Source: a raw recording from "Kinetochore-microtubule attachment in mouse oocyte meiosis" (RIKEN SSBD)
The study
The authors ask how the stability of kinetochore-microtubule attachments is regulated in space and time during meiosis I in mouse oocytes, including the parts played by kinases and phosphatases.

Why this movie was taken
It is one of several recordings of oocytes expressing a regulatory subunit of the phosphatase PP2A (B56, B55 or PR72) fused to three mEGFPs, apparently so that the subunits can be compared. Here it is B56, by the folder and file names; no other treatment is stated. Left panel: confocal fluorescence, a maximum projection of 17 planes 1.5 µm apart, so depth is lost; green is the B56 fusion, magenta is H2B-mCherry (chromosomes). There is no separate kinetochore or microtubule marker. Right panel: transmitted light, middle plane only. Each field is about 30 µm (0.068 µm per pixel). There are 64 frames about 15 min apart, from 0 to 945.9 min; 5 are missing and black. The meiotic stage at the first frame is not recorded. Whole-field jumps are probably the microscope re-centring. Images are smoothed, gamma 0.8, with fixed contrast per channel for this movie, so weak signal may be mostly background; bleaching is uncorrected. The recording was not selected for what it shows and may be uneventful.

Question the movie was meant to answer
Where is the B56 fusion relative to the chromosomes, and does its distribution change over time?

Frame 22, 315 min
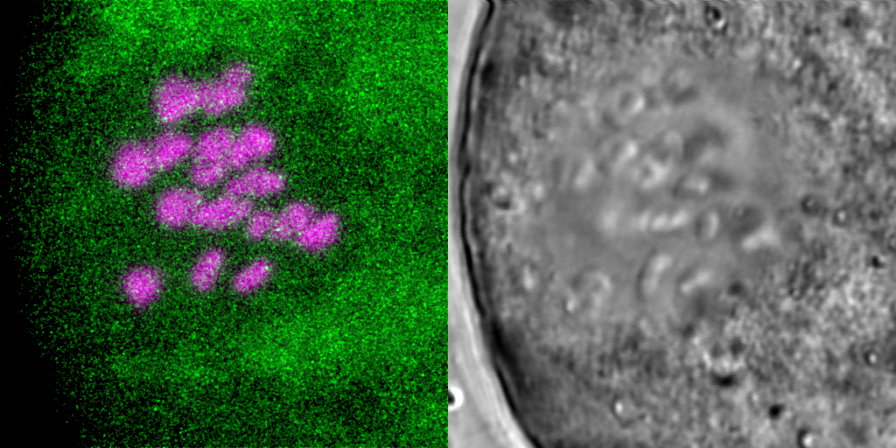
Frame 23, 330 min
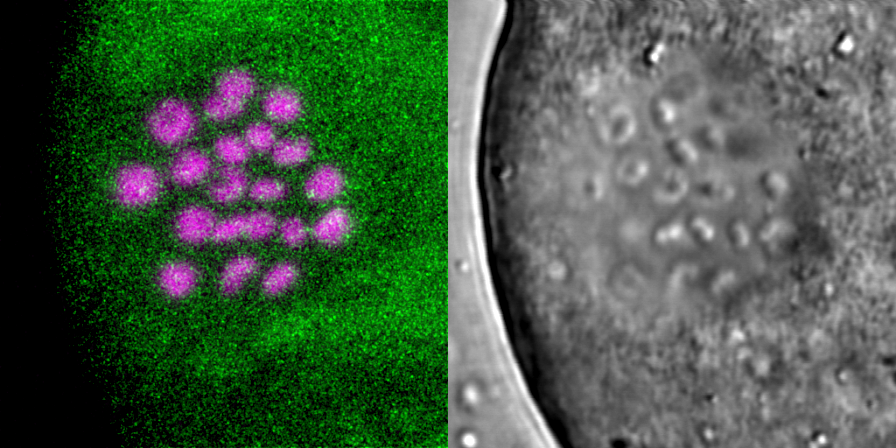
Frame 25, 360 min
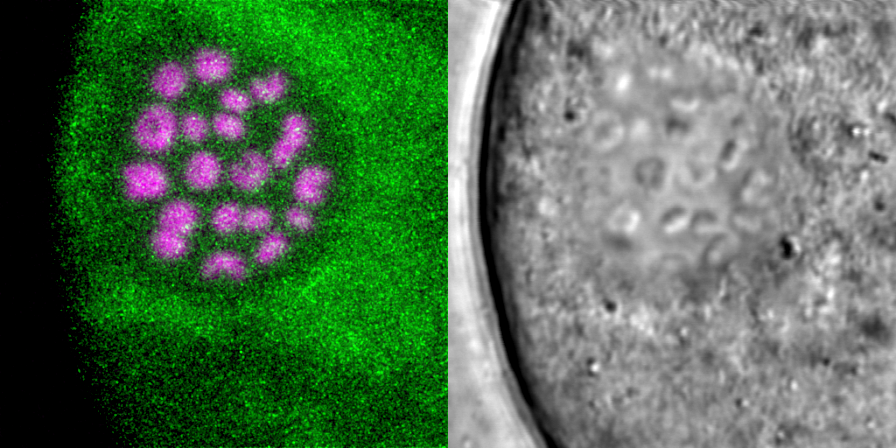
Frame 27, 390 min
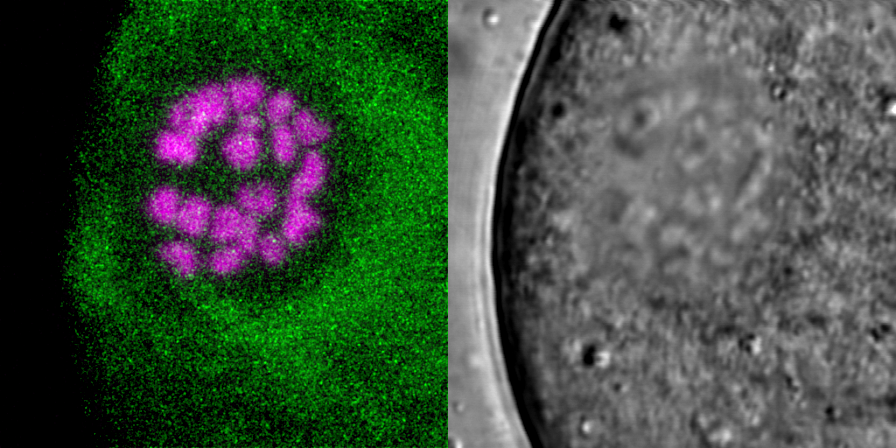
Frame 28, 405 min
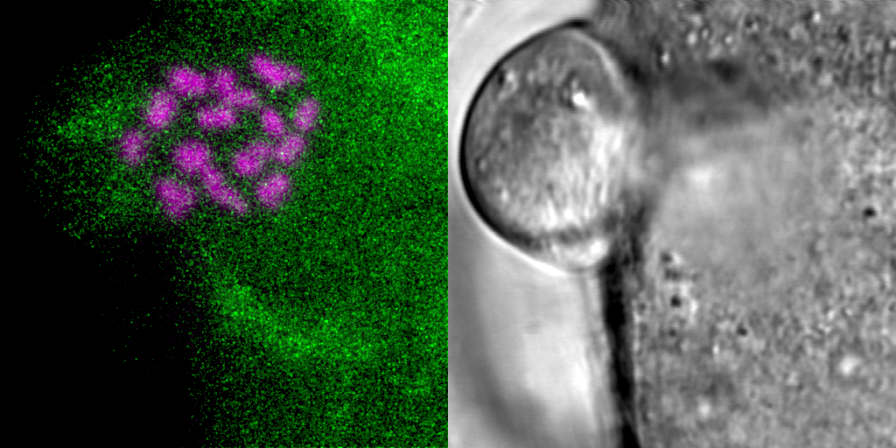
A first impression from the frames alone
B56 appears on bivalents only after congression, weakens one frame before visible anaphase, and is gone at 405 min. Seen: chromatin shows no B56 excess up to about 255 min, a slight one at 285-315 min and a clear one at 330-375 min. The excess halves at 390 min while H2B-mCherry stays bright, and is lost at 405 min, when the bulge appears. Inference: phosphatase builds up on chromosomes as attachments mature and starts to leave as the bivalents compact, before homologues are seen apart. The 390 min decline is the less explained part and rests on one frame of weak signal. Established: BubR1 and shugoshin bring PP2A-B56 to kinetochores and centromeres. No marker here shows which site is used.

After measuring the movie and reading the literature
Phosphatase gathers on chromosomes before division, then leaves
In 2 of 4 mouse eggs recorded, the phosphatase subunit B56 gathered on the paired chromosomes and was gone by the first frame in which they separated; a weakening one frame earlier was seen in one egg, not in the other, and may or may not be true early release.

Two tests the claim needs could not be run: three-dimensional signal at marked kinetochores, and sampling finer than 15 min. Replication also limits it: B56 gathers on bivalents and leaves at anaphase in 2 of 4 B56 oocytes, and weakens beforehand in 1 of the 2 that can be tested.

In the main oocyte the gathering is real. Bivalents show no B56 excess up to 255 min, a marginal one at 270-300 min and 17-26% over the adjacent spindle zone at 330-375 min; an independent regression is clear from 315 min. B55 and PR72 chromosomes show no such rise in meiosis I, and bleed-through from H2B is excluded. The spindle turns end-on at the same time, which may set the apparent onset and size, though end-on PR72 and L16 bivalents show no excess.

The signal here is diffuse. Its placement at kinetochores rests on L6, where dots at bivalent ends appear at about frame 16, before all chromosomes are aligned, and persist until the frame before separation. 'Only after congression' is therefore not general. L16 and L20 lack such dots, although injected dots of L6 size would have been detected.

At 405 min the excess is zero, with local green higher than before and anaphase visible. L6 loses its dots just as abruptly.

The 390 min decline is harder. The absolute excess falls 2.5-fold, while local green falls too. Packing accounts for only 2-5%. Degrading the earlier frames to the same brightness leaves the observed value lower in all six comparisons, by 1.3-4.2 standard errors depending on the dimming model. By normalised slope the change is within or near error. In L6 the top dots fall 9%, within error, in the last frame before separation, although its spot score drops from 6.0 to 4.8. An early release is thus possible but unreplicated.

Projection could contribute: the maximum projection discards depth, stacks paired kinetochores in end-on spindles and favours bright noise; display clipping hides weak signal. It could alter the onset, size and dip, but it would not by itself produce L6's dots and their disappearance.

Seen: rise, loss, and dots in one oocyte. Untested: receptor, BubR1, Cdk1 and any effect on attachments. Progressive recruitment of PP2A-B56 is the source abstract's own conclusion and is repeated in the nearest paper opened, PMC7072534. The source paper could not be read. What is left as possibly new is one frame in one oocyte, so interest is low.

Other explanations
1) Spindle tilt: the clear rise (frames 22-24) coincides with the spindle turning end-on, stacking both kinetochores. Probably affects onset and size (45%); as sole cause under 10%, because end-on PR72 and L16 bivalents show no excess and L6 rises in side view. 2) Dimming or focus explains the dip: for, green drops by about half in two frames and H2B edges soften; against, a check still leaves a shortfall of 1.3-4.2 SE and packing contributes only 2-5%. About 60%. 3) Early release: for; against, L6 dot amplitude in its last frame before separation is 8.97+-0.58 against 9.86+-0.62 one frame earlier and 9.44+-0.62 at equal green (frame 20). About 30%. Note against my reading: the L6 spot score fell from 6.0 to 4.8 and, divided by local green (9.3 to 12.4), falls more. 4) Shared laser flicker: not found. 5) Oocyte differences in expression or free fusion protein explain L16 and L20: plausible, untested.

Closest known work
Nearest opened: PMC7072534 (passages), a review: phosphorylated BubR1 and PP2A-B56 accumulate at kinetochores during metaphase I in mouse oocytes, citing Yoshida 2015. Same: the rise. Differs: the passages read give no loss kinetics at anaphase. PMC7363986 (passages), mouse oocytes: restates CDK1-BubR1-PP2A stabilisation at 4-6 h after GVBD; no live B56 in the passages read. PMC7787666 (passages), C. elegans: B56 moves from midbivalent and kinetochore to central spindle at anaphase I; other species and site. PMC6398977 (passages), HeLa: B56 isoforms split between centromere and kinetochore; mitosis. PMC4703885 (abstract only; not opened): Cdk1 promotes PP2A-B56 binding to RepoMan, reversed in early anaphase. Left as possibly new: only the one-oocyte fall within 15 min before separation.

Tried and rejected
Shared laser flicker (zero-lag correlations -0.35 to 0.34). H2B bleed-through. End-on view as sole cause (PR72, L16). Packing as cause of the dip (2-5%); my first draft leaned on packing and this test came out against it. Failure to detect as the reason for no dots in L20 and L16 (L6-sized dots would show; dots of amplitude 3 would mostly not). One run returned nothing and was repeated as checks. MII excesses not used: masks merge or meet the cell edge. The B55 spike at frames 39-42 not used: chromosomes out of field at frame 40.

